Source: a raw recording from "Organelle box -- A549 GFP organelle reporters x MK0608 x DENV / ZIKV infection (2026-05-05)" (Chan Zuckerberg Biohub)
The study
Live A549 human lung adenocarcinoma cells carrying one GFP organelle marker and one mCherry virus reporter are imaged with or without infection, and with MK-0608 (an inhibitor of viral genome replication) or its solvent DMSO.

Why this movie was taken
It is one of 16 fields of the uninfected, DMSO vehicle control, for comparison with Zika-infected and MK-0608 wells. Fields may overlap and are not independent replicates. Top left: GFP-TOMM20 (mitochondrial outer membrane), a maximum projection that may not span the cells' whole depth. Top right: label-free phase, one plane. Bottom left: mCherry pAL17, a ZIKV translocation sensor; from general knowledge, such sensors are anchored in the endoplasmic reticulum and enter the nucleus once cut by viral protease. Bottom right: merge, GFP green, mCherry magenta. Spinning-disk confocal, 0.353 µm per pixel, four frames at 0, 6, 12 and 18 h after the first frame. Contrast is fixed, fluorescence has gamma 0.7, and bright parts can saturate. Bleaching, drift and focus are uncorrected. Cells may move, divide or detach unseen between frames.

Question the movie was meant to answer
In uninfected, vehicle-treated cells, what do the mitochondria, the sensor's location and the cell layer look like over 18 h, and does anything change?

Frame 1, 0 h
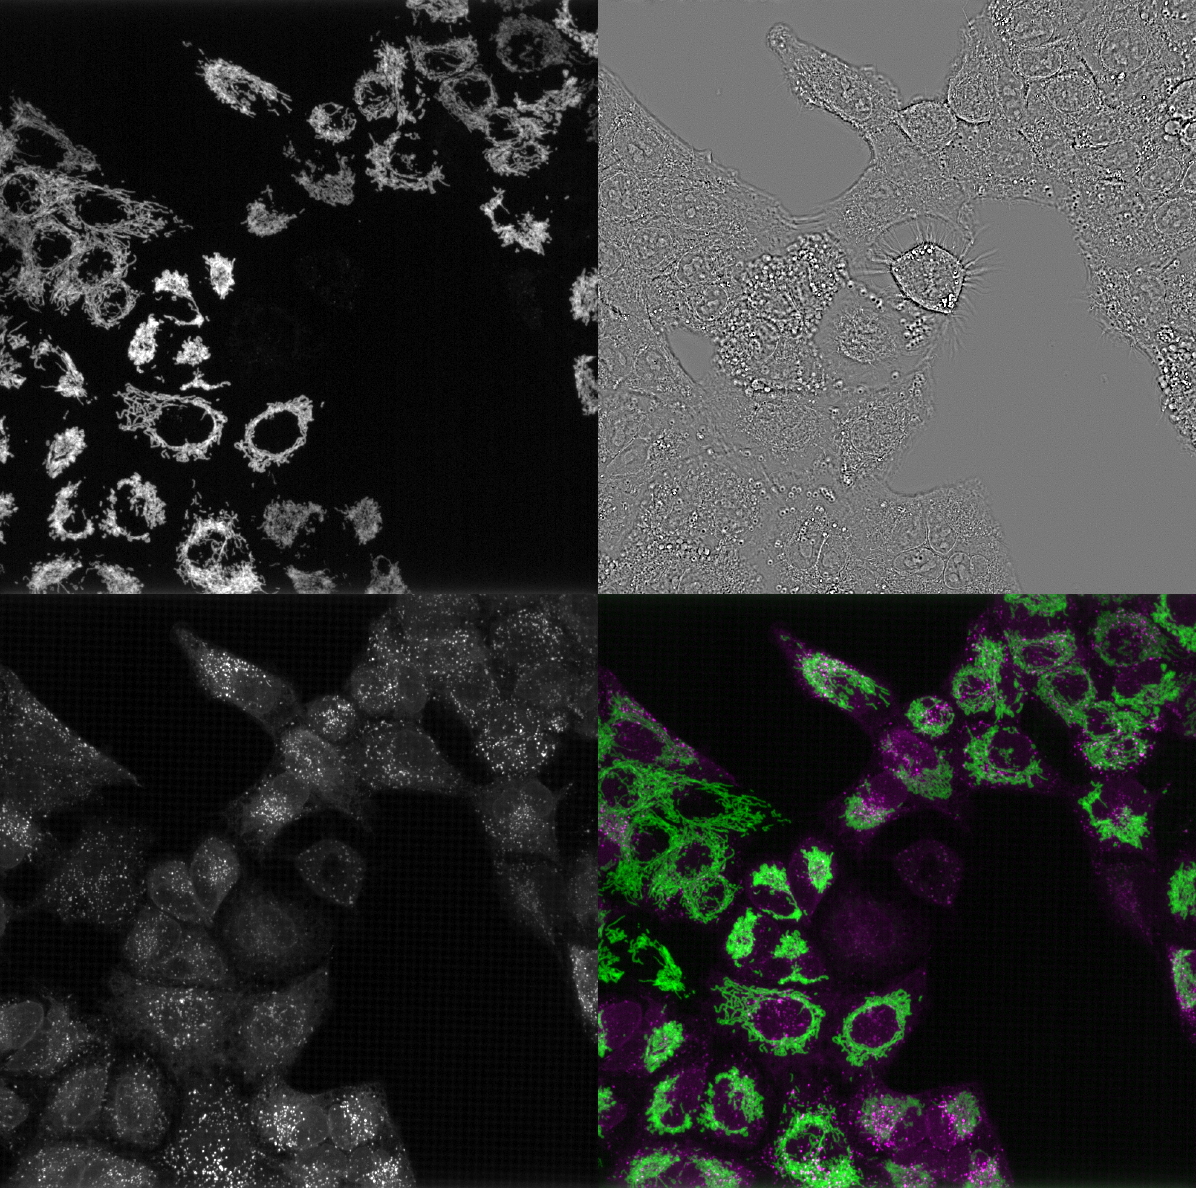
These A549 cells, a lung-derived epithelial line, form a patchy, attached sheet with open ground for spreading. GFP-TOMM20, part of the import machinery in the mitochondrial outer membrane, outlines organelles that fuse, divide and travel along microtubules. The pAL17 sensor should stay anchored in the ER unless viral protease cuts it and releases its reporter to the nucleus. With no virus and only DMSO, this well tests how much mitochondria, sensor and sheet change on their own.

Mitochondrial organization already varies between neighbours: one cluster carries long, interwoven filaments, some cells wrap mitochondria around the nucleus, and others pack them into dense clumps, so compact mitochondria alone cannot signal infection. Two adjoining cells at the gap have almost no TOMM20 signal yet contain sensor, most likely reflecting low GFP expression rather than absent mitochondria.

The sensor forms a cytoplasmic haze with bright puncta, without clear, strong nuclear accumulation, as expected without viral protease. The puncta may be lysosomes holding acid-resistant mCherry, or sensor aggregates; no marker distinguishes these. One of the TOMM20-dim cells has rounded and pulled in its edges, leaving radiating retraction fibres. Its sensor avoids a compact central body, about 6 by 9 µm and smaller than neighbouring nuclei, as ER would avoid condensed chromosomes, so it is probably in mitosis; cells losing adhesion also leave such fibres (PMC10165398). A nearby patch is rich in granules or vesicles, possibly a sign of stress, but most cells remain spread.

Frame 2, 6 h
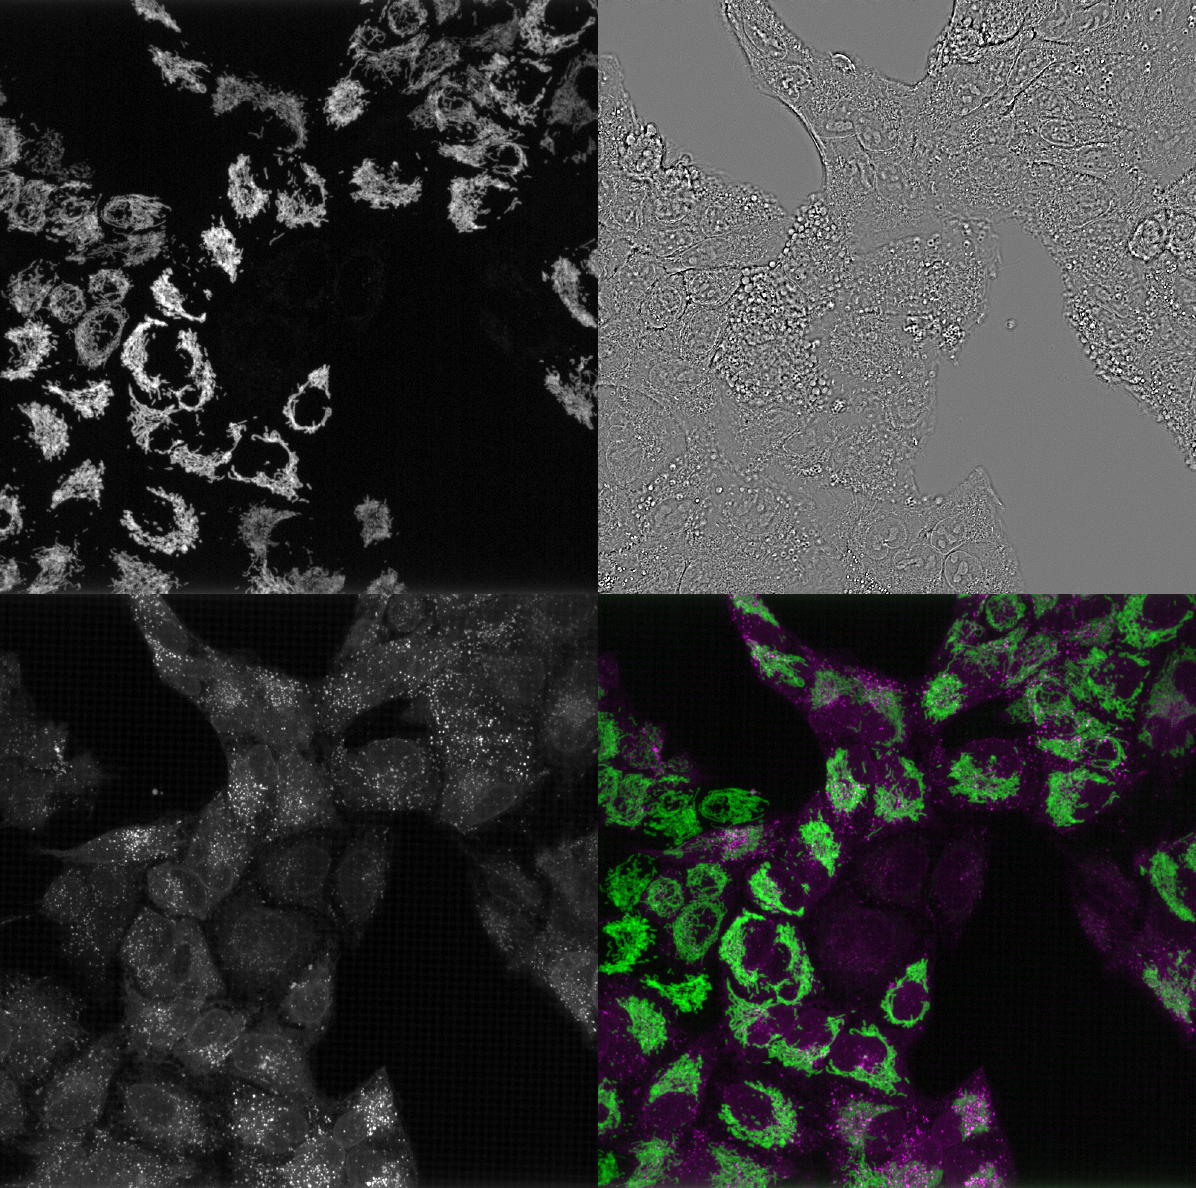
The cells have rearranged the sheet and spread, cutting open ground from about 30% to 23% of the field. The retracted, TOMM20-dim cell is gone, and two spread, equally dim cells lie near its place beside their old dim neighbour, which still has one large nucleus. The missing cell probably divided and its daughters respread and inherited low GFP expression, which favours mitosis over lost adhesion, although the division itself fell between frames. Elsewhere two small rounded cells adjoin within the sheet, almost without either reporter; they could be new daughters or dying cells.

Cells broaden the bridge between the two gaps, probably through migration and spreading. On the far side of the smaller gap, one stretch of edge has pulled back over only about 120 µm², and granular, rounded cells there suggest local retraction or stress. The vesicle-rich patch persists.

Where long filaments interwove, cells now carry smaller, more perinuclear mitochondrial networks, still visibly filamentous. Cell crowding or replacement by migration could explain this as well as fission. Some TOMM20-positive cells there show little sensor and would report protease poorly. Elsewhere the sensor remains hazy and punctate, faintly rimming some nuclei as an ER-anchored protein could, without clear nuclear accumulation.

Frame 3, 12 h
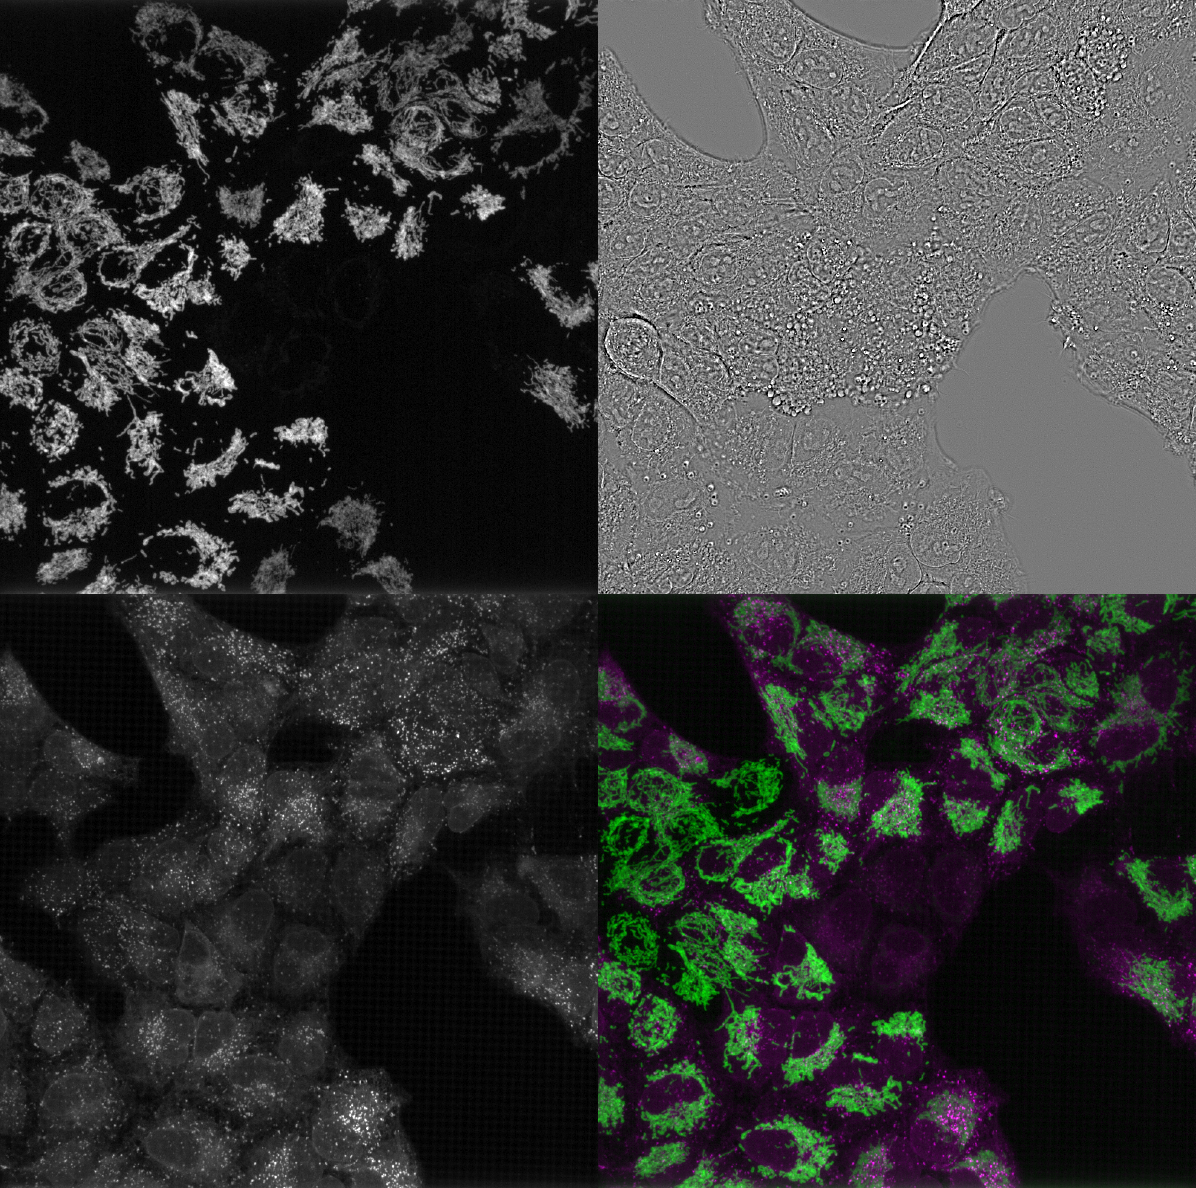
The cells keep migrating and spreading, and the sheet closes in on its open ground, now about 17% of the field: the gap whose edge had pulled back has shrunk to a smoothly rimmed hole, and neighbours have filled the notch of the larger gap. Flat cells now occupy the retracted edge, so that retraction was local and temporary. One TOMM20-positive, sensor-poor cell has rounded within the sheet, perhaps to divide, though detachment is also possible; its mitochondria form a filamentous ring.

The TOMM20-dim group now has four spread cells. The two probable daughters remain, and where the old neighbour held one large nucleus there are two dim cells with smaller nuclei, one of them lobed or double. The old neighbour probably divided unseen, perhaps with imperfect nuclear separation, although an arriving dim cell is also possible. The vesicle-rich patch now spreads over these cells as well as TOMM20-bright ones; vesicular cells may have moved over or among them, or these cells may have accumulated vesicles.

Mitochondria show no single trend. Long interwoven filaments are again prominent in one cluster, while cells elsewhere carry compact or short, separated mitochondria. This weakens any reading of the 6 h change as sheet-wide fission.

The sensor stays hazy and punctate, with several nuclei darker than the cytoplasm and none clearly filled, consistent with an uncut reporter.

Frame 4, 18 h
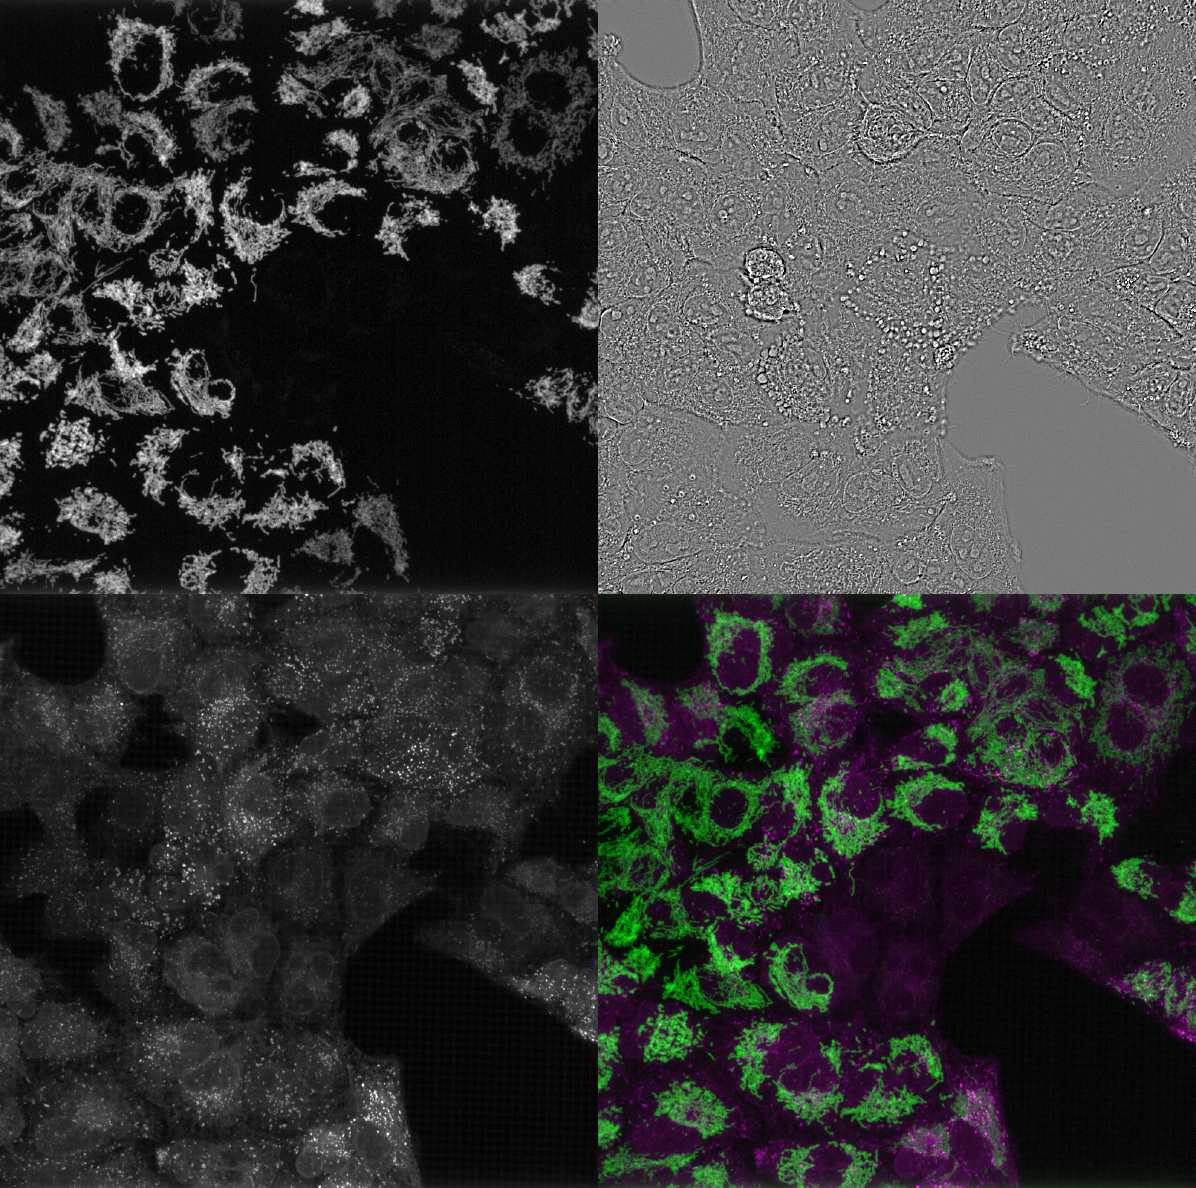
The cells cover more of the remaining open ground, reducing it from about 17% to 12% of the field. The smooth-rimmed hole has shrunk to a corner and the small opening beside it has filled, while the cells flanking the larger gap have narrowed its apex and reduced its visible area by only about 15%.

The cell rounded at 12 h is no longer visible as such. Elsewhere, two small rounded cells adjoin within the sheet and could be new daughters, although their granular surfaces also allow dying cells; both hold TOMM20-labelled networks. A larger rounded cell lies in a patch almost without either reporter, so phase alone reveals it.

The four TOMM20-dim cells persist. The lower two, where the large-nucleus cell had been, now show two and about three separate sensor-rimmed nuclei or lobes, which strengthens the idea of an imperfect division, though overlap between cells could add to the count. The vesicle-rich patch has thinned into strings that partly trace cell borders and also lines one TOMM20-bright cell. The vesicles have probably been redistributed with cell movement, and the dim cells stay spread beneath or around them.

Mitochondria still form long filaments in some cells and short, compact networks in others, so their form varies without a sustained sheet-wide shift. The sensor remains hazy and punctate, with rims around some nuclei and no strong nuclear accumulation. Over 18 h, this control therefore changes mainly by cell movement, rounding and probable division, without evident sensor translocation.

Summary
Uninfected A549 cells maintain an adherent, migrating sheet while mitochondria are remodelled and transported, and an uncut sensor should stay anchored to the ER. At 0 h, a rounded TOMM20-dim cell hung by retraction fibres beside the gap, its sensor excluded from a compact centre as in mitosis. By 6 h, two spread, dim cells lay near its place, suggesting an unseen division followed by respreading. Its dim neighbour, with one large nucleus until 6 h, was replaced by two dim cells at 12 h, with several nuclei or lobes between them by 18 h, probably another, imperfect division. One edge had pulled back slightly at 6 h, but flat cells reoccupied it by 12 h. Cells progressively covered open ground, from about 30% of the field at 0 h to 23, 17 and 12%, leaving the larger gap narrowed but unclosed. Rounded cells, single or paired, appeared at 6, 12 and 18 h; division and death remain unresolved. Mitochondria ranged from perinuclear clumps to long networks: long filaments in one cluster gave way to smaller, still filamentous networks at 6 h, and were prominent again at 12 and 18 h. The sensor stayed hazy and punctate throughout, without strong nuclear accumulation. A vesicle-rich patch spread over the dim cells by 12 h and thinned into strings by 18 h.

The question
The movie answers this partly. All four frames show a predominantly cytoplasmic sensor with puncta and faint nuclear rims, so there is no evident translocation; two infected fields from the same experiment, by contrast, filled many nuclei with reporter by 12 h. Mitochondrial shape varies between neighbours at every time, without a sustained sheet-wide shift. The cell layer does change: it fills over half of the open ground between 0 and 18 h, with local retraction at 6 h, occasional rounding and probable divisions. Six-hour gaps prevent tracking most cells, so fates and brief mitochondrial changes are missed. Weak nuclear signal could hide in the haze without an ER or nuclear marker. One field cannot establish well-wide rates, nor the effects of DMSO, infection or MK-0608.

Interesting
1. TOMM20-dim cells persist beside bright neighbours in every frame, and their group grows from two to four. Their dimness probably reflects low, heritable transgene expression (moderate confidence); mitochondrial loss is less likely. MitoTracker, endogenous TOMM20 staining and lineage tracking would distinguish these and test whether the multi-nucleated pair arose by a faulty division.

2. Some TOMM20-positive cells carry little sensor, for example in and below the long-filament cluster in every frame, and a few cells visible in phase carry almost neither reporter. They could be scored as uninfected even after infection. I am fairly sure expression is uneven, less sure of its cause. Antibody staining for viral protein, compared with sensor level per cell, would measure missed infections.

3. The phase vesicles do not coincide with the sensor's bright puncta more than nearby positions do, at any time, so they are probably not the same compartment (moderate confidence, because phase is one plane). They may be lipid droplets, swollen endosomes or surface blebs. BODIPY, LysoTracker, a membrane dye and z-stacks every few minutes would identify them and show whether cells make, carry or receive them.

